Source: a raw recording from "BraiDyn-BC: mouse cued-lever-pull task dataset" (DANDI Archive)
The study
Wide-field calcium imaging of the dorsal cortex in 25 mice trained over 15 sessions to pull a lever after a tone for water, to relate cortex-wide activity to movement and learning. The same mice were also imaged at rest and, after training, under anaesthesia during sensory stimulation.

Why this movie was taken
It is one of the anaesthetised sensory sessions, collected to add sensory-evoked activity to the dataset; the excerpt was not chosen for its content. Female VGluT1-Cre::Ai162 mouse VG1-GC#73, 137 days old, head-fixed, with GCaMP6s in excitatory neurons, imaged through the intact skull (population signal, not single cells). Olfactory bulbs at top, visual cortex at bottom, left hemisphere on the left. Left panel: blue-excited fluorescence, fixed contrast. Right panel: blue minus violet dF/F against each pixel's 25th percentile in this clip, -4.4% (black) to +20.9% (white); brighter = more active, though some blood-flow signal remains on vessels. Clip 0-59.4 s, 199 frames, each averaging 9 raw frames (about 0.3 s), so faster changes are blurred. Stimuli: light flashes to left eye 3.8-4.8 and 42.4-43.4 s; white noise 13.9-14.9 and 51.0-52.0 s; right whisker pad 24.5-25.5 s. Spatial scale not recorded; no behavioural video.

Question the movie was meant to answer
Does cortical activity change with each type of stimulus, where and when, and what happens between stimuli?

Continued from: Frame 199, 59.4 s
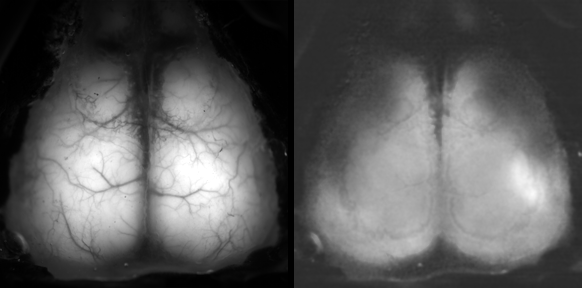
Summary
Excitatory neurons across the dorsal cortex alternate between silent and active states, a network rhythm known from other anaesthetised brains. Recurrent, callosal and thalamic connections probably spread each active state, while potassium currents, synaptic depression and inhibition may end it. GCaMP6s reports this cycle with a lag, because calcium and indicator clear slowly after firing stops.

From deep silence, activity usually began in frontolateral cortex of both hemispheres and reached posterior cortex within about 0.3-0.6 s (2.7, 8.4, 18.0, 21.9, 39.0, 54.0 s); a mostly front-to-back course is known for spontaneous slow waves in other anaesthetised mice (PMC9722264). One spontaneous wave ran mainly back to front (30.6-31.5 s), and the restart at 48.6-49.2 s had mixed origins. After incomplete lulls, medial and posterior cortex often dominated while frontolateral cortex stayed weak or dropped out (12.3, 32.7, 59.4 s). Limb/trunk somatosensory networks sometimes fired as the rest shut down (20.4, 41.7 s). The second flash, arriving during quiet, drove right visual cortex (42.9-43.2 s), and a cortex-wide active state led by visual and retrosplenial cortex followed.

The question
The movie answers partly. Vision gives the clearest response: the second left-eye flash activates right visual cortex by 42.9 s, about 7% above the left, while other cortex is silent, and right visual dominance persists at 44.7 s. The first flash shows a right bias at 4.2-4.8 s on top of a spontaneous wave, after which visual cortex on both sides stays active while the rest falls to baseline (5.7-6.0 s). Noise was followed twice by a cortex-wide state (14.4 and 51.6-51.9 s), without a distinct auditory focus. The single whisker stimulus came in a shallow lull and was followed by a similar bilateral rise (24.9-25.2 s), without a separable left barrel response. Comparable rises follow roughly one or two in ten arbitrary moments, so triggering is possible but unproven. Between stimuli, cortex kept cycling between deep silence (30.3 s) and strong activity (12.3, 34.2, 59.4 s).

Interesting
1. Paired limb/trunk patches fired while surrounding cortex went silent (20.4, 41.7 s). Local networks may escape shutdown through shared thalamic or callosal drive, or unseen limb twitches may feed them. I am fairly sure of the events, not their cause or exact area. Limb EMG, touch mapping and callosal silencing would test this.

2. Visual cortex fired anew within a second of both flashes ending (from 5.4-5.7 and 43.8 s). The first time it was bilateral and confined to visual cortex, unlike the broad posterior rise without a flash at 11.4 s; the second time it led a cortex-wide state. A thalamocortical late phase is possible, but with two trials my confidence is low to moderate. Many flashes timed to silent or active states, compared with sham times and with thalamic recordings, would test it.

3. The olfactory bulbs rose slowly from about 34 s, the left to about 5% near 46 s and back below 1% by 56 s, while the right stayed near 3% for longer, a time course much slower than the cortical cycle. Mitral and tufted cells may have followed slow changes in breathing or odour, but blood flow or drift is possible; confidence is low to moderate. Respiration recording, naris block and bulb electrophysiology would test it.

